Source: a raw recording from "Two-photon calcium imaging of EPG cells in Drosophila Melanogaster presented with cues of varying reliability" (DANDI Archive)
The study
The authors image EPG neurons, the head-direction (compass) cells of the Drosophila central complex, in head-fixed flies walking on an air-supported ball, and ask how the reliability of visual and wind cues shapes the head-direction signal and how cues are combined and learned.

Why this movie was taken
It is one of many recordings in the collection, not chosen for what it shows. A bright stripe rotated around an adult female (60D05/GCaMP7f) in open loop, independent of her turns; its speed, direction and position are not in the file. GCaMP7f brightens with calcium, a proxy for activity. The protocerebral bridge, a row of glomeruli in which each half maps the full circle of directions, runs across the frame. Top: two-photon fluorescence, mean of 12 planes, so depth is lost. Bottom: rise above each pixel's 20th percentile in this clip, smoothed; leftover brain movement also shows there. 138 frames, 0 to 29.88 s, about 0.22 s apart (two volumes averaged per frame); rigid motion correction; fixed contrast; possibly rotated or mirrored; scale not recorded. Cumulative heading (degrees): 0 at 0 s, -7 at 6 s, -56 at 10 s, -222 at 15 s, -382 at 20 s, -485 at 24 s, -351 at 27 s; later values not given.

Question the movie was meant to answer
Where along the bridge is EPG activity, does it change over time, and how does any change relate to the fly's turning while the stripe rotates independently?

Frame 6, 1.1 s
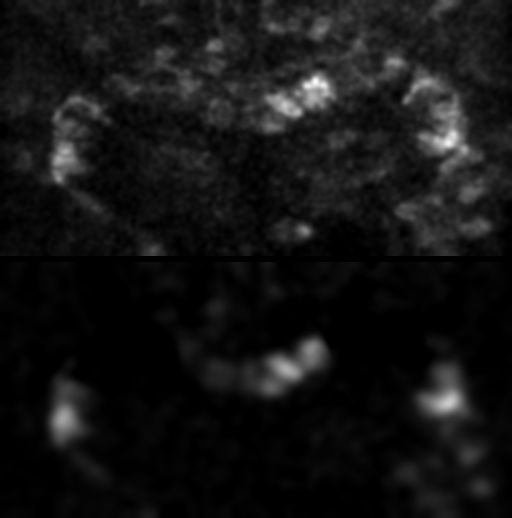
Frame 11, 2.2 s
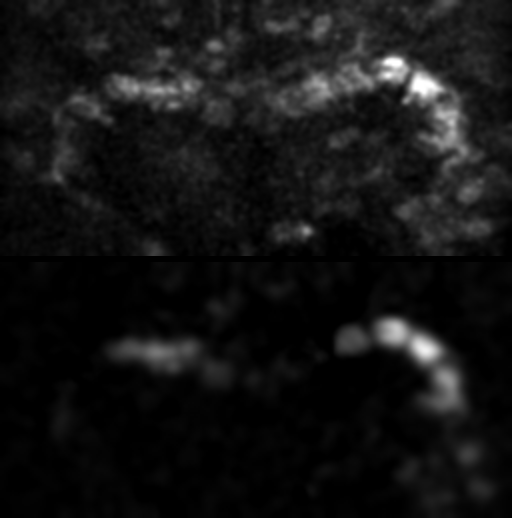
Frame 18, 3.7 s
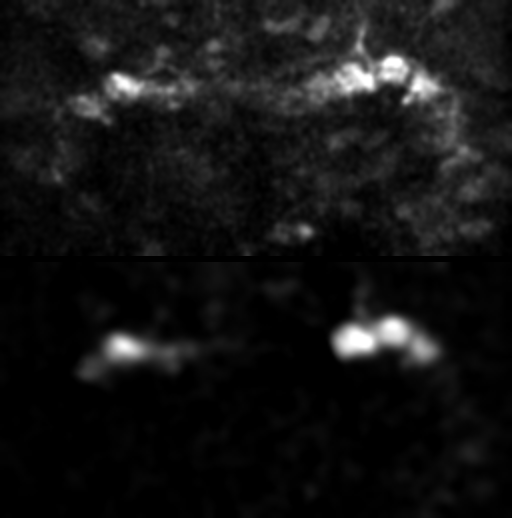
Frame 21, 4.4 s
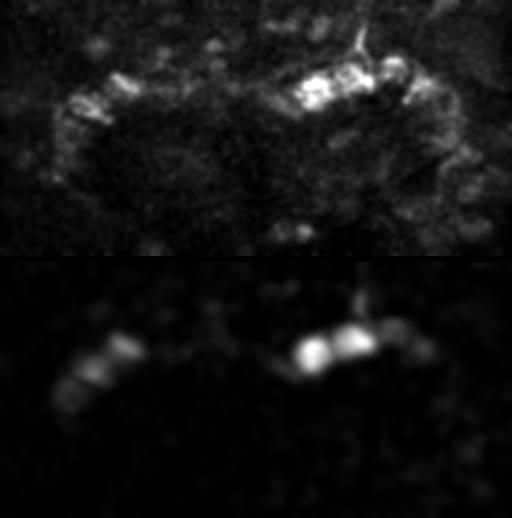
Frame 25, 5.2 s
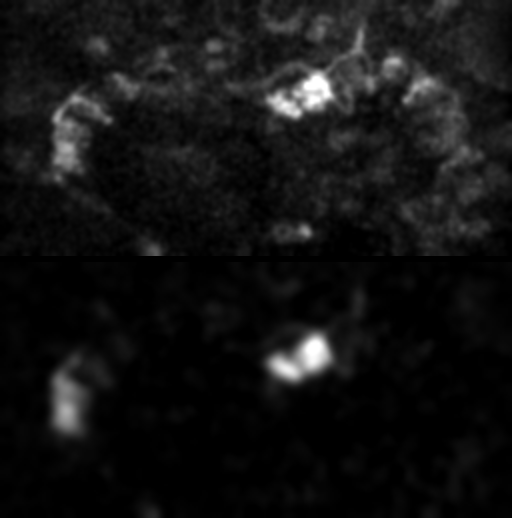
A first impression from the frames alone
Different departure routes from the wrap reach nearly the same compass position on schedule. Seen: after every departure the stronger half's fourth and fifth glomeruli dominate at about the same point in a 5.7-5.9 s cycle. The route differs: at 6.8-7.6 s activity spreads outward and the lateral end lights last; at 12.6-13.7 and 17.9-19.2 s the lateral end lights while the old pair persists and distant glomeruli grow in place; at 24.6-25.5 s activity goes cleanly across the wrap. Returns instead pass neighbour to neighbour. Inference: the destination is imposed from outside, probably by the stripe regaining influence, while the network's state or self-motion picks the route. A target roughly opposite the old bump would make both ways round the ring similar in length, so small biases could decide.

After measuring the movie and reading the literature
Compass signal rejoins its lap by different routes
In one fly watching a stripe circle around it, the brain's compass signal stalled once per lap and then rejoined the same repeating path in 5 of 5 laps, once by sliding cleanly forward and otherwise backward or through a smeared-out state; why the route varies is not known.

What could not be tested comes first. The stripe's position is not in the file, so its control of the compass bump is inferred. The test of whether turning selects the route gave no reliable answer.

What is seen: in one fly, the bump repeats a lap on a 5.8 s clock. It slides smoothly one way, stalls near one ring position, and then reaches the far side. Five of five departures do this, with returns on the clock to within 0.4 frame. Phase spread goes from 9 degrees before departure to 108 during it and 6 degrees eight frames later, under three normalisations. The routes differ: one departure crosses forward as a coherent bump, one goes backward through intermediate glomeruli, three pass through a diffuse state. Against the first reader's wording, the fifth departure lands 25-52 degrees from the others before merging, and the third and fourth are not a simple swap of bumps.

Averaging was checked. Simulated abrupt jumps, blurred by calcium decay and two-volume averaging, lower the fit of a two-bump mixture to 0.48-0.78; the third and fourth departures fall to 0.19 and 0.01, the second to 0.35. Blur alone therefore does not readily explain two of them and is marginal for the other. The simulation also exposed a forward bias in my route index, so the first departure's route is uncertain, and the third and fourth lose their sign under z-scoring. Averaging 12 planes removes depth.

Why the destination repeats: the periods in four of four measurable stripe movies, from two flies, lie near the protocol's 60, 90 and 180 degrees per second, and phases converge despite different turning. Re-locking to the stripe is likely. A sparsely occupied sector appears in both movies of this fly although the bump moves in opposite directions, but its depth depends on normalisation.

Why the route varies: turning predicts the sign in five of five departures here, three of five and six of nine larger-turn events in the other fly, and one of five like-for-like crossings in this fly's second movie. A sparse-sector crossing, selected afterwards, gave three of three. Pooled rho is about -0.35 with p 0.08-0.09. I lower that reading to 0.2. Small biases or noise when bump and cue are nearly opposite fit at least as well.

The nearest paper opened is PMC5306390, where a modelled bump slides or jumps to a cue. What remains new is the measured lap-to-lap route variation under one steady stripe, in five laps of one fly. Extended Data Fig. 7 of the source could show related traces; I could not see it.

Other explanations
1) Turning sets the destination: disfavoured by convergence under different turning; about 5%.
2) Turning selects the route: 5 of 5 signs match in the main movie, using a closed-loop movie of another fly for the sign (slope -0.79, r -0.85), but rho -0.7, p 0.19, and three signs are weak (see index bias). Among events with at least 10 deg turning, 82045 matches 3 of 5 and 82059 6 of 9 (7 of 9 under other scalings). In the same fly's other movie the like-for-like crossing matches 1 of 5 (0 of 5 with dF/F); the crossing over its sparse sector, chosen afterwards, matches 3 of 3 (2 of 3 with z-score). Pooled over 26 events in 3 movies rho is -0.35 to -0.36, permutation p 0.08-0.09, gone at 1-2 s offsets. About 20%.
3) Noise or small biases when bump and extrapolated clock position are nearly opposite: lag reaches 140-175 deg in deps 2-4 and at most 71 in dep 5 at the sampled points. About 45%.
4) Dep 5 is ordinary forward tracking, deps 2-4 are re-locks after losing the cue: compatible with 2 and 3.
5) Averaging and calcium decay blur an abrupt jump: partly; does not reach the observed loss of fit in deps 3 and 4, marginal for dep 2. About 20%.
6) Movement artefact: unlikely (at most 1.1 raw px; halves agree).

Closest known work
Nearest opened: PMC5306390 (passages), a spiking bridge model in which the bump slides or jumps to a new cue position; it attributes sliding or jumping when a stimulus moves to Seelig and Jayaraman 2015. Same: one cue position reached in two ways. Left as new: lap-by-lap variation of route in a calcium recording under one steadily rotating stripe, with measured convergence; in 5 laps of one fly.
PMC12321575 (passages): source; bump follows or ignores shifted cues; routes not described in what I read.
PMC11365315 (passages): ring model alternating between tracking a moving cue and its own speed; model only.
PMC5328262 (passages): model of a 270-deg arena with a blind gap; this arena was 360 deg.
PMC5440168 (passages): cue jumps can reset the bump; P-EN neurons encode angular velocity; mechanism for rival 2.
PMC12724720 (passages): cue tracking and plasticity; no route analysis in passages read.
Not read: PMC4704792 (Seelig and Jayaraman 2015, id from memory, not in the collection); Kim et al. 2017.

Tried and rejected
Crossfade of two fixed bumps and of old bump plus any later template: poor for deps 3 and 4, borderline for dep 2. First smear simulation (end of) compared the wrong template, so is discarded; replaced by a check. A check was a syntax error. An uncorrected pooled correlation (p 0.02-0.04) was replaced by within-movie permutation. Turning setting the destination: not supported. Not possible here: stripe log; heading finer than 1 s or later than 27 s; image-to-heading alignment; depth, since planes are averaged. 82042 not analysed further.

